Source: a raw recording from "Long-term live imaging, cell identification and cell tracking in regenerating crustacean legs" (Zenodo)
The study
The authors amputate thoracic legs of adult transgenic Parhyale hawaiensis, glue the leg cuticle to a coverslip and image through the transparent cuticle for days, without continued anaesthesia, to follow and track cells after amputation.

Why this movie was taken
It belongs to a collection made to establish the imaging method and to supply data for cell tracking; it was not chosen for a particular event. It shows a T4 leg of a young adult at 29 C, cut at the distal carpus. Grey is H2B-mRFPruby in nuclei, induced by heat shock 12-24 h before amputation; cuticle and granular cells may autofluoresce. Proximal is left and the cut end right (inferred); separate tissue at upper left may be a neighbouring leg (inferred). 198 frames, one every 20 min, 0 to 65.7 h after imaging began; the delay from amputation is unknown, inferred to be short. 0.311 µm per pixel. Maximum projection of 15 planes 1.86 µm apart, shift-corrected, so depth is lost; the brightest nuclei are saturated. Heat shocks may be repeated during imaging (times unknown), and brightness drops abruptly at frame 115 (38 h), probably an acquisition change, so brightness does not report regeneration.

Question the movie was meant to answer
How do the cells and tissues of the leg stump move, divide and change in arrangement after amputation, where and when?

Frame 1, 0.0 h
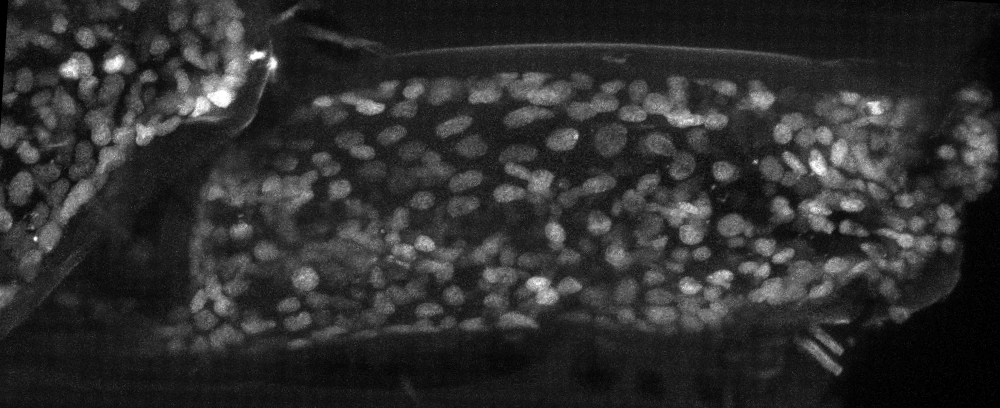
The carpus stump is a tube of living tissue inside a rigid cuticle. A single-layered epidermis secretes that cuticle and encloses muscle, nerve, tendon cells and haemolymph with circulating haemocytes. H2B-mRFPruby marks chromatin, so it reports where nuclei are, how they are shaped and when they divide, but not cell borders or cell type.

In other Parhyale work, haemocytes and a melanised clot seal an amputated leg, epidermis closes beneath the clot, and cells near the wound later proliferate and rebuild the missing segments, with epidermis and muscle coming from separate progenitors. The recording can test where and when movement and division begin here.

At this first time point the stump looks intact but not yet reorganised. Oval, well-spaced nuclei through the mid-carpus are probably epidermis seen face-on, while flattened nuclei lining the margins are the same layer seen edge-on. Nuclei crowd toward the cut, many of them elongated, and a clump protrudes at its outer edge; these are probably haemocytes and damaged tissue gathered at the wound, although the projection also stacks several layers there. No clear mitotic figures stand out, and in the close-up nearly all nuclei have smooth interphase outlines, consistent with an early, pre-proliferative state.

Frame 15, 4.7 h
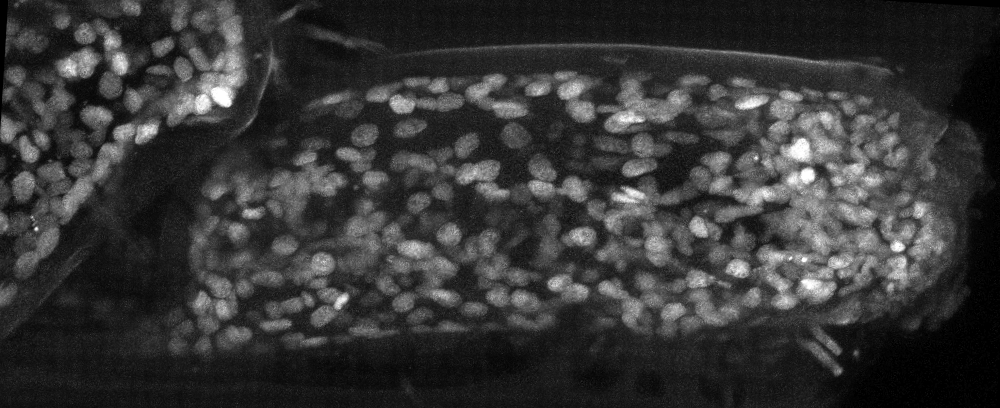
Cells are piling up behind the wound, probably as haemocytes arrive from the haemolymph and reinforce the plug. The loosely spaced distal carpus begins to fill by 1.7 h, and by 4.0 h small, irregular, overlapping nuclei pack it into a rounded cap. Recruitment explains this better than proliferation: the filling takes only a few hours and I see no convincing mitoses. Advancing epidermis may contribute too: in other Parhyale legs haemocytes plug the wound within minutes and an epithelial layer can lie beneath it by 5 h (PMC5079749), and nuclear position alone cannot separate the two populations here.

Paired bright bars in the mid-distal stump could suggest anaphase, but elongated nuclei there persist for hours, so they are probably flattened interphase nuclei. One of them moves about 12 µm toward the body between 0.7 and 4.7 h, against the filling, so internal tissue, perhaps cut muscle, tendon or nerve, is retracting meanwhile.

The protruding clump loses its distinct nuclei, leaving a faint dome outside the cap, consistent with extruded cells breaking down into clot. Within the cap, a ring-like nucleus at 0.7 h, and later compact bright nuclei and small fragments, suggest some damaged cells are dying or being engulfed.

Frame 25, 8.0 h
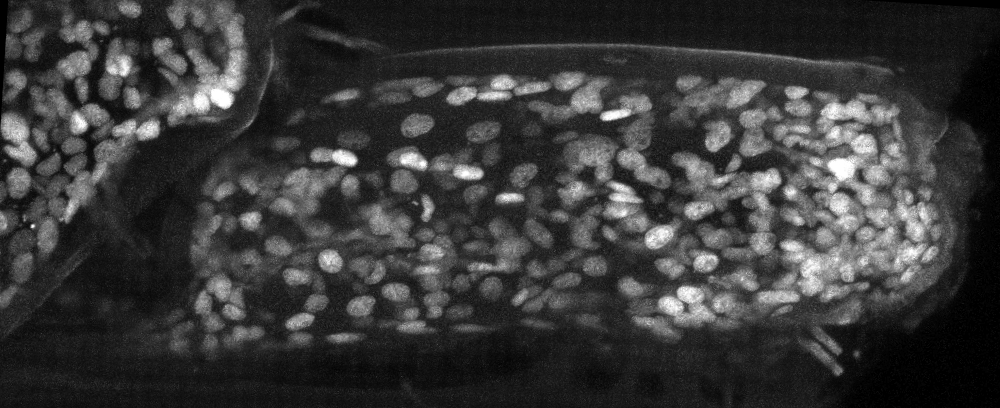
The epidermis now appears to be moving toward the wound. In the mid-distal carpus, two separated, smooth oval nuclei each travel distally about 30 µm in under 3 h, roughly 11 µm/h. Farther back, similar nuclei also shift distally, but one that I can follow covers only about 15 µm in 3.3 h. Averaged over the projection, distal motion is strongest in the mid-distal carpus, about 5-6 µm/h, fades to about 1 µm/h near the proximal end, and falls to 1-2 µm/h inside the packed cap. Cells behind therefore follow those ahead of them, as expected of a spreading sheet, and slow as they run into tissue already filling the wound.

The paired flat nuclei in this region do not join the flow; they shift a few micrometres the other way while these neighbours pass them. Tissue drift therefore cannot explain the flow, and their persistence confirms that they are not anaphase. They probably belong to a deeper tissue held proximally, such as tendon or muscle.

The cap stays packed, and small bright granules shift nearby, either autofluorescent granular haemocytes or engulfed debris. One close nuclear pair in the proximal stump at 7.3 h might be a division, but migration remains the dominant visible response.

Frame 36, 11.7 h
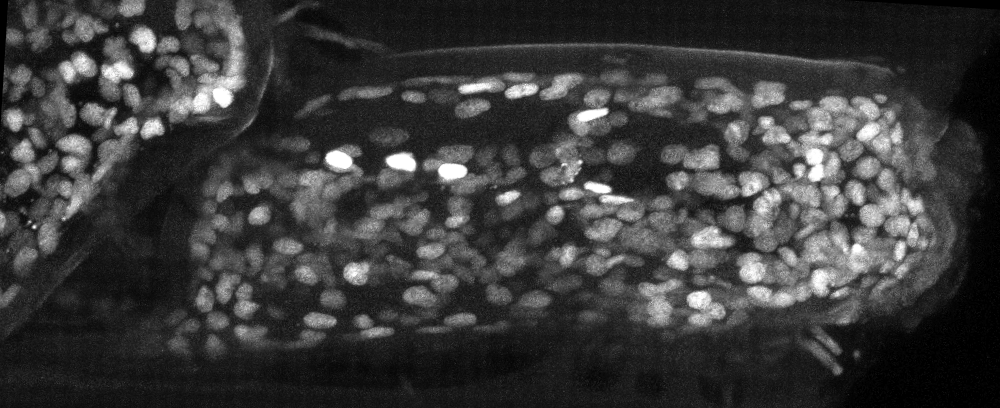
The distal flow of probable epidermis continues, more slowly, and now clearly includes cells well behind the wound. An oval nucleus in the proximal half, under the upper margin, advances about 17 µm in 3.7 h, mostly after 10 h, and a bright one in the mid-distal stump covers a similar distance. At roughly 4.5 µm/h, both lag the fastest earlier cells.

Internal tissue moves the opposite way. The flat pair and a flat nucleus above it shift about 5-8 µm toward the body, and the three bright nuclei behind them about 4, 3 and 1 µm, most of it before 10 h. The movement shrinks toward the body, as expected for muscle or tendon held at its proximal end and shortening from its cut side.

A nucleus-poor gap opens distal to the pair, probably because the flow carries cells away from it while this tissue retracts.

The cap now shows rounder, more distinct nuclei, and its edge draws back slightly beneath the nucleus-free dome. Two compact bright bodies within it shift about 7 µm proximally after 10.3 h, against the flow. This may mean living tissue is separating from the clot, but a closed epidermis cannot be resolved. The two bodies emerge from one bright spot, so division, fragmentation and overlapping nuclei all remain possible.

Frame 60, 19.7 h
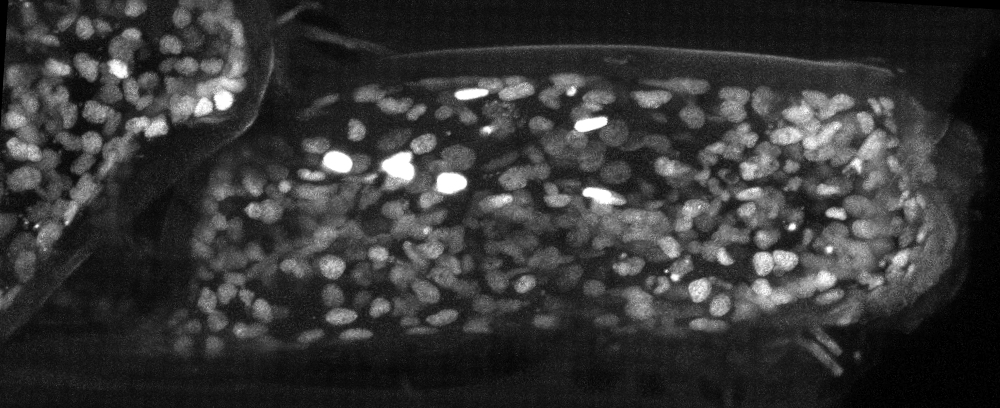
The stump is shifting from packing cells into the wound plug to thinning and remodelling it. Until about 13 h the cap remains dense; from 15.7 h nucleus-free spaces open between its cells, and compact bodies about 2 µm across, much smaller than the nuclei, appear in changing places. These are probably pyknotic fragments of dying cells or granules in haemocytes, so death, clearance or dispersal could all be loosening the plug.

Distal flow also looks weaker locally: a probable epidermal nucleus in the lower distal stump stays within a few micrometres of its position throughout. Meanwhile nuclei repopulate the gap distal to the flat pair after about 15.7 h, and others spread into the sparse band beneath the upper margin, so the gap was temporary. Elongated nuclei line the inner face of the clot, and by about 18 h a blurrier layer of nuclei lies just inside them. Either could be the covering epithelium, although closure remains unproven.

Adjoining round nuclei in the cap by 19.7 h could be sisters, but I see no convincing mitotic figure.

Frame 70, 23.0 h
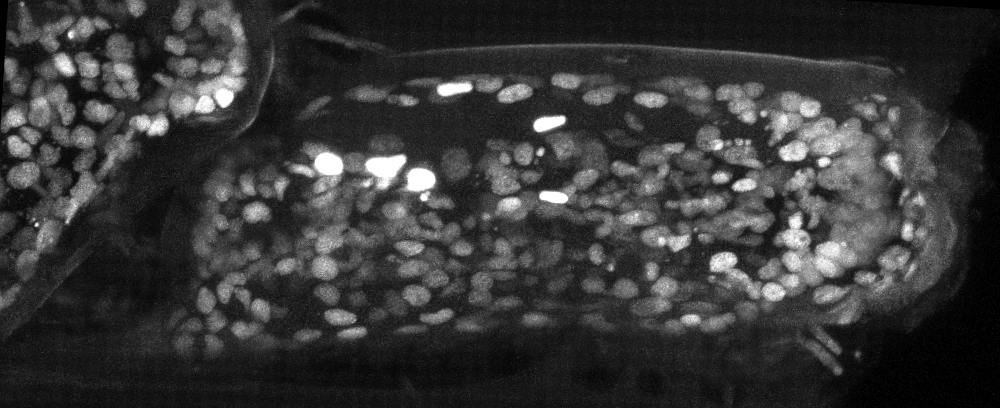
Internal tissue has abruptly recoiled toward the body, probably because muscle or tendon lost a distal attachment, perhaps under contraction. Between 19.7 and 20.3 h the flat pair comes apart: one nucleus jumps about 12 µm proximally, while its partner shifts about 6 µm distally and stays on that side. A flat nucleus in the haemolymph space beneath the upper epidermis jumps about 12 µm with the first, and the three bright nuclei behind them move about 9, 4 and 3 µm. Lower-margin epidermal nuclei stay put, so the whole leg did not drift. Neighbours parting in opposite directions favours tearing over contraction alone, as in other Parhyale legs, where distal muscles detach and degenerate (PMC5079749). A smaller step of about 5 µm follows at 22.3-22.7 h.

Around the same time, a nucleus-poor space opens beneath the upper epidermis and persists, probably a haemolymph channel, although a change in imaged depth could contribute.

In the plug, clusters of compact bodies and a central cavity appear and then shift, which fits continuing cell death, clearance or haemocyte movement. From about 21 h a thin dark line separates the elongated nuclei against the clot from the blurrier layer inside them, so that inner layer may be a closed wound epidermis. The suspected sister nuclei move apart, with no mitosis seen.

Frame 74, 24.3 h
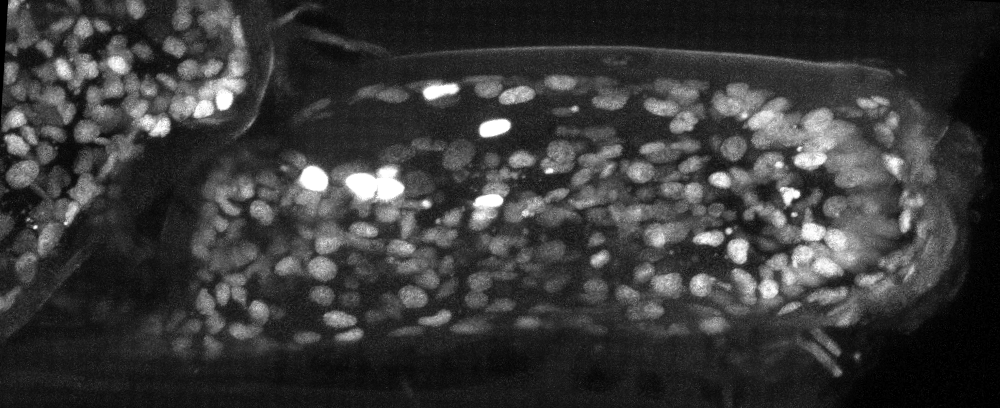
Internal tissue shortens toward the body again, in steps rather than continuously. The recoiled flat nucleus holds still until 23.3 h, then moves proximally about 11 µm in 20 min, about 7 µm in the next, and only 2 µm by 24.3 h. The large bright nuclei behind it follow in graded fashion, roughly 8, 6 and 5 µm in total, while lower-margin epidermis shifts no more than 2-3 µm. Repeated pulses that decay like this fit muscle contracting, or pulling loose from a failing distal attachment; nuclei alone cannot separate the two.

The flat nucleus in the haemolymph space travels with them, about 17 µm in all, and a bright flat nucleus on the upper margin shifts 4-5 µm while its neighbours hardly move, so both probably belong to the same tissue rather than to epidermis.

As the bright nuclei bunch together, a smaller one emerges from the triangular middle one, most likely an overlap being exposed, not division.

Several dim nuclei appear in the space beneath the upper epidermis for one frame only, supporting a haemolymph channel carrying haemocytes. Bright compact bodies keep shifting within the plug.

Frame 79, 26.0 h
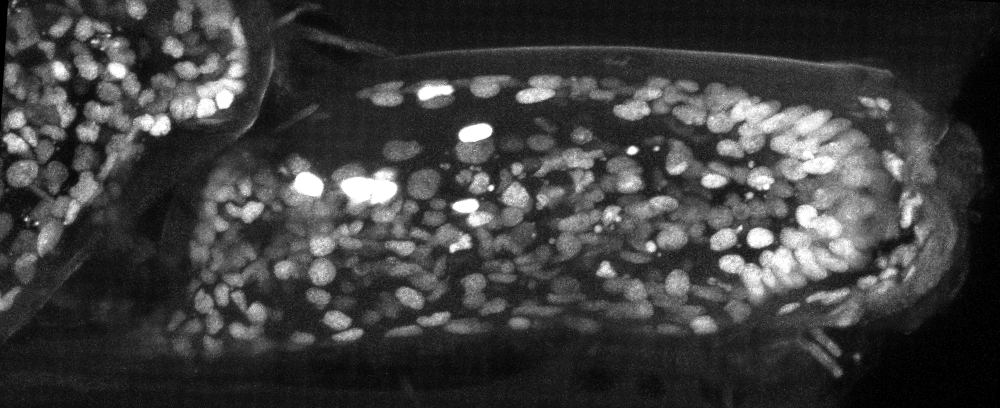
The wound epidermis is organising into a columnar epithelium beneath the clot. In the distal stump, blurred, crowded nuclei resolve by about 25 h into side-by-side elongated nuclei, clearest by 25.7-26.0 h. They fan outward around the tip, while epidermal nuclei farther back stay flat. Cells probably become tall as the sheet crowds or contracts at its end; I see no convincing mitosis, and fewer overlying nuclei may also sharpen the view.

The nucleus-free cleft between this layer and the clot becomes clearer along the lower side, so the epithelium is probably detaching from it. This is the strongest evidence yet for closure, though depth is lost. The flattened nuclei against the clot lie outside the cleft, so they are probably trapped haemocytes or remnants, not the covering epithelium.

Inside, compact granules gather against a rounded nucleus, perhaps in a phagocytic or granular haemocyte. The recoiled flat nucleus and the one in the haemolymph space retract together by another 7-8 µm in steps after 25 h.

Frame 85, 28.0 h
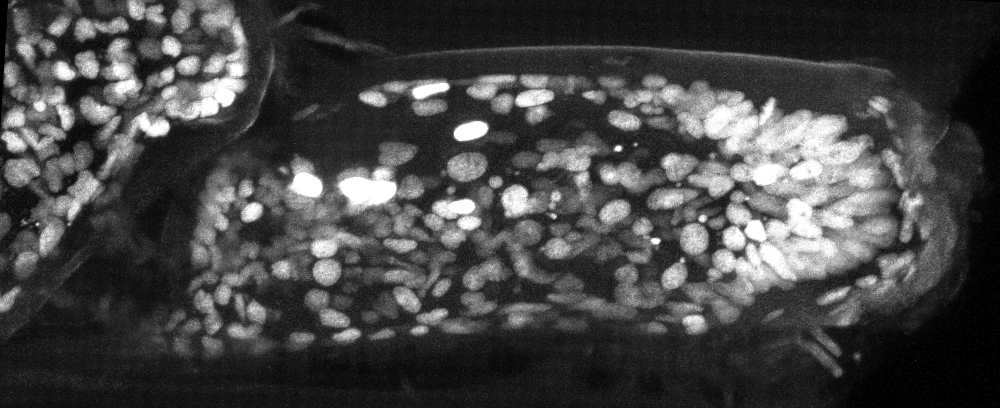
The wound epidermis is consolidating as a tall columnar epithelium. Its centre, still blurred at 26.0 h, resolves by 28.0 h into long, radially aligned nuclei reaching the tip, about 13 µm by 5-6 µm, and the nucleus-free cleft beneath the clot persists. The continuous array strengthens the case for closure. Nuclei also brighten in the neighbouring tissue, so part of this clarity is a signal change rather than biology.

Behind the epithelium, rounded nuclei now fill much of the space between its two flanks. Several of these cells hold nearly still throughout, so they are probably resident rather than circulating; their neighbours may be incoming mesodermal cells or haemocytes, or epithelium seen obliquely. I see no convincing mitosis.

A cluster of compact bodies near the upper flank changes shape and shifts several micrometres between frames before leaving by 28.0 h, which fits a granule-laden haemocyte, perhaps clearing debris. The recoiled flat nucleus and the large bright nuclei behind it move no more than about 3 µm, so the pulsed retraction has paused.

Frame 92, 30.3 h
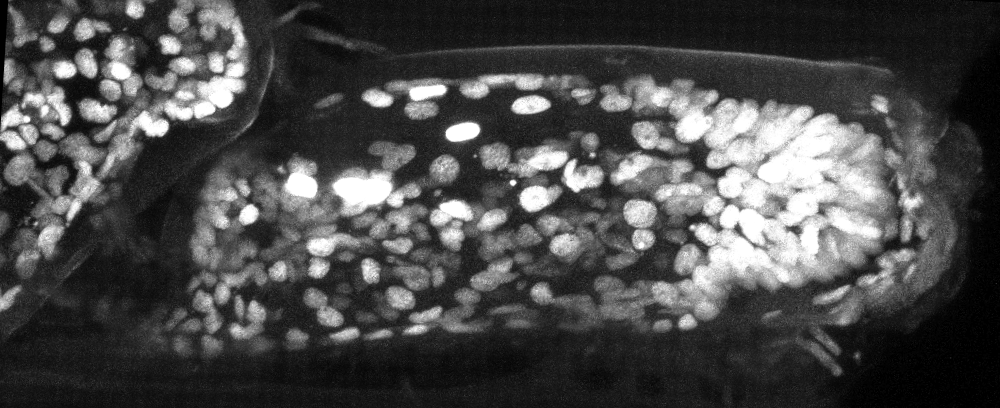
The stump has started to proliferate: the first division that can be followed is in the lower proximal stump, well behind the wound. A rounded interphase nucleus at 28.0 h becomes bright and clumpy at 28.3 h, and at 28.7 h two compact chromatin bodies face each other there about 10 µm apart. They move to about 15 µm apart by 29.3 h, round up into two small nuclei and stay in place to 30.3 h. Condensation, separation and persistence of both daughters make a chance crossing of cells unlikely. The cell lies among internal nuclei, but epidermis above or below is possible in projection.

Other bright bars are less certain. One about 10 µm long beside the inner epithelium at 29.3 h could be a metaphase plate, but no daughters can be assigned to it. A slender body in mid-stump at 28.7 h lasts one frame and could be a plate or a deforming haemocyte; a crescent hugging a nucleus from 29.7 h looks more like a haemocyte.

The wound epithelium stays columnar, and its lower flank draws inward, widening the cleft. Its brighter H2B signal may reflect repeated heat shock, so it does not show activation. Internal tissue shifts only about 2 µm, so retraction remains paused.

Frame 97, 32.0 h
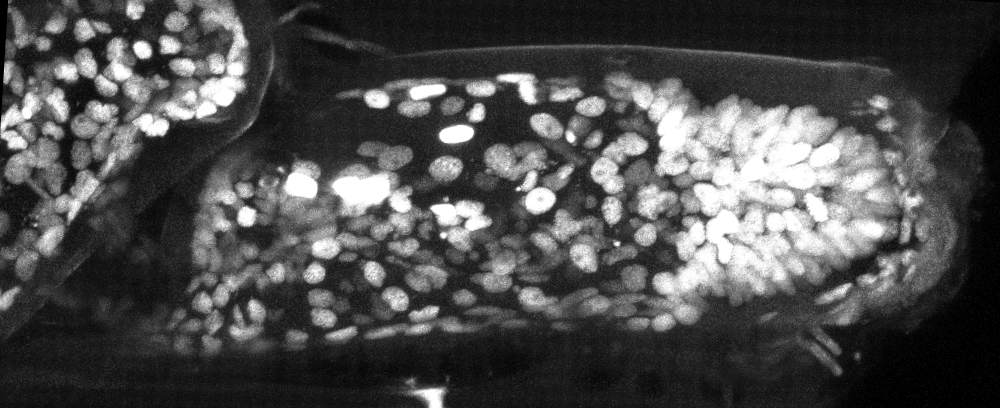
Mitosis has reached the distal stump, alongside rapidly moving haemocytes. Just behind the wound epithelium, a large round nucleus, still interphase-like at 30.7 h, is replaced at 31.0 h by two bright curved bodies about 7 µm apart in a shared dark halo, and by 31.3 h by two separate nuclei about 13 µm apart. This follows one cell through anaphase to its daughters. Within the epithelium, a rounded nucleus gives way to a jagged, bright bar by 31.7-32.0 h, a possible metaphase plate that needs daughters to confirm it.

Sinuous bright nuclei or chromatin bodies change shape and place within 20 min, most like haemocytes squeezing through tissue or carrying engulfed material. Rounded nuclei also occupy the distal haemolymph channel, narrowing it.

The columnar zone spreads several micrometres proximally along its upper flank, suggesting that more epidermal cells are crowding and becoming tall, and nuclei near its inner edge drift the same way at roughly 3 µm/h. The proximal bright nuclei hardly move, so retraction farther back remains paused.

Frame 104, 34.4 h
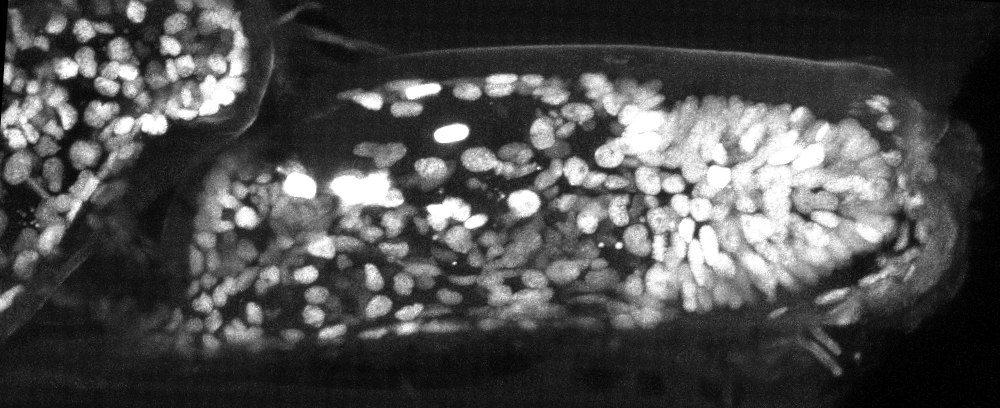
The distal stump, including the wound epithelium, is now proliferating. In the epithelium's upper flank, a coarsely textured nucleus at 33.0 h becomes two compact bars about 12 µm apart at 33.4 h. At its inner edge, a ragged plate at 33.4 h becomes two bodies about 10 µm apart, flanking a dark space, at 33.7 h. A condensed nucleus in a rounded halo at 33.4 h and a jagged plate in a clear halo at 34.0 h, both deeper in the sheet, fit prometaphase and metaphase, though I cannot assign their daughters. Farther back, two parallel bars about 7 µm long and 2-3 µm apart at 33.4 h resemble early anaphase but are gone by 33.7 h, so a crossing haemocyte remains possible.

The earlier distal flow has reversed. Several resident nuclei just behind the columnar zone move about 5-9 µm proximally, while the large bright proximal nuclei shift only 1-2 µm. Because movement is greatest near the epithelium, which also extends slightly proximally along its lower flank, the growing or crowding epithelium may be pushing them; contraction of internal tissue between the two regions is an alternative. The tip itself hardly advances, so there is no outgrowth yet.

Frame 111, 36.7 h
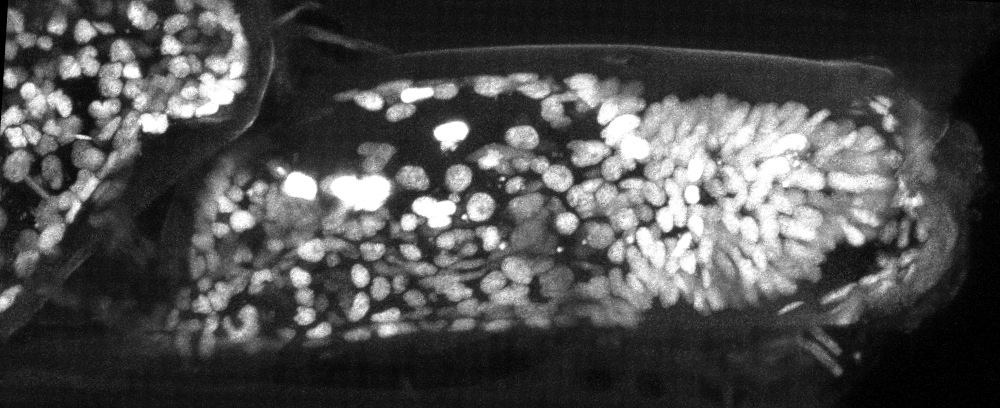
The distal stump keeps proliferating while its tissue shifts toward the body. At the inner edge of the columnar wound epithelium, a single very bright nucleus, round at 34.7 h, splits into two ragged parallel bars at 35.0 h and into two bright nuclei by 35.4 h, which stay side by side to 36.7 h. A neighbour shows the same paired bars at 35.0 h, with two nuclei there at 35.4 h. At 36.4 h a plate-like bar occupies a clear halo near the inner edge, probably another metaphase. Several cells close together thus divide within about an hour, as in other Parhyale legs, where quiescence gives way abruptly to a burst of division (PMC5079749).

The epithelium's upper inner edge moves about 5 µm proximally. Behind it, several cells shift 5-8 µm and one bright round nucleus moves about 13 µm, fastest after 36.4 h, while the most proximal bright nuclei stay put. Because the largest movement is not at the epithelial edge, pushing alone, which I suggested earlier, is insufficient; active migration or internal contraction probably contributes.

The cleft beneath the clot widens into a cavity, as expected if the epithelium's lower tip is pulling away. There is still no outgrowth.

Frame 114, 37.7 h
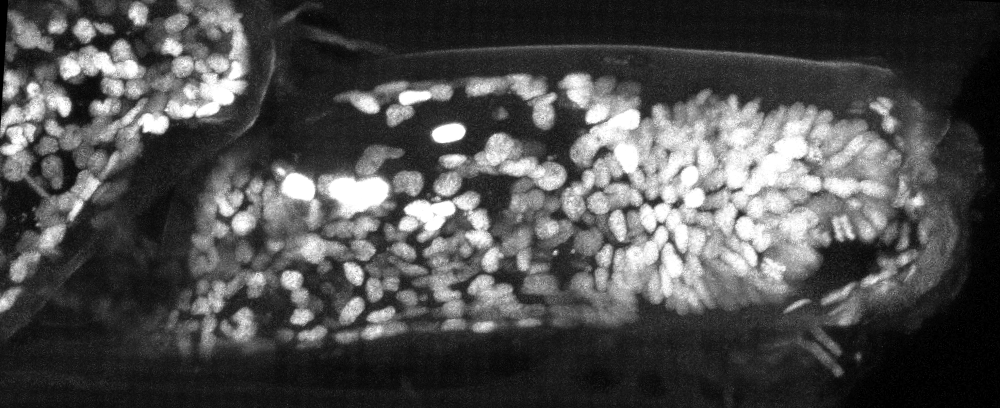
Proliferation continues behind the wound epithelium, where two internal cells can be followed through mitosis. A large oval nucleus at 37.0 h is replaced at 37.4 h by a ragged chromatin plate about 9 µm long, and by 37.7 h two compact nuclei flank that place about 10 µm apart, across the plate's long axis. A neighbour precedes it, going from a round, coarsely textured nucleus at 36.7 h to a plate about 10 µm long at 37.0 h, then to two nuclei about 9 µm apart across that plate at 37.4 h. These cells lie among the internal tissue, so they may be mesodermal progenitors, but epidermis above or below is possible in projection.

At 37.7 h, the columnar epithelium shows parallel chromatin bars beside the cavity, fitting anaphase at its outer, apical face, where tall epithelial cells usually divide. The bars separate along that face, so both daughters would stay in the sheet.

Some cells behind the epithelium move another 6-7 µm proximally, while the bright proximal nuclei hold still. The tip does not grow out.

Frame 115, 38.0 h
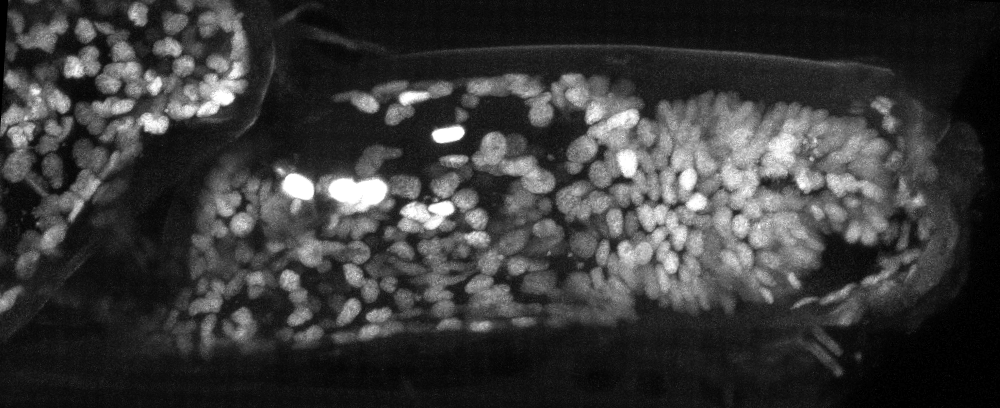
The wound epidermis keeps dividing, and another epithelial division can be followed between frames. In the lower flank of the columnar zone, near the cavity, a ragged chromatin mass resembling prometaphase or metaphase at 37.7 h is replaced at 38.0 h by two short bars about 9-10 µm apart. The bars face each other across the separation axis, as expected in late anaphase or telophase. They lie several micrometres closer to the epithelium's outer face and separate roughly along it, consistent with an apical division that adds both daughters to the sheet. The earlier parallel bars farther distally are no longer distinct, and I cannot assign their daughters.

In the upper distal flank, compact bodies stand out in a dark space, probably dying-cell debris or haemocyte granules. Neighbouring resident cells shift only 1-2 µm, so the proximal displacement has paused here. Dimming affects the neighbouring tissue too, so it does not indicate lost chromatin or reduced activity.

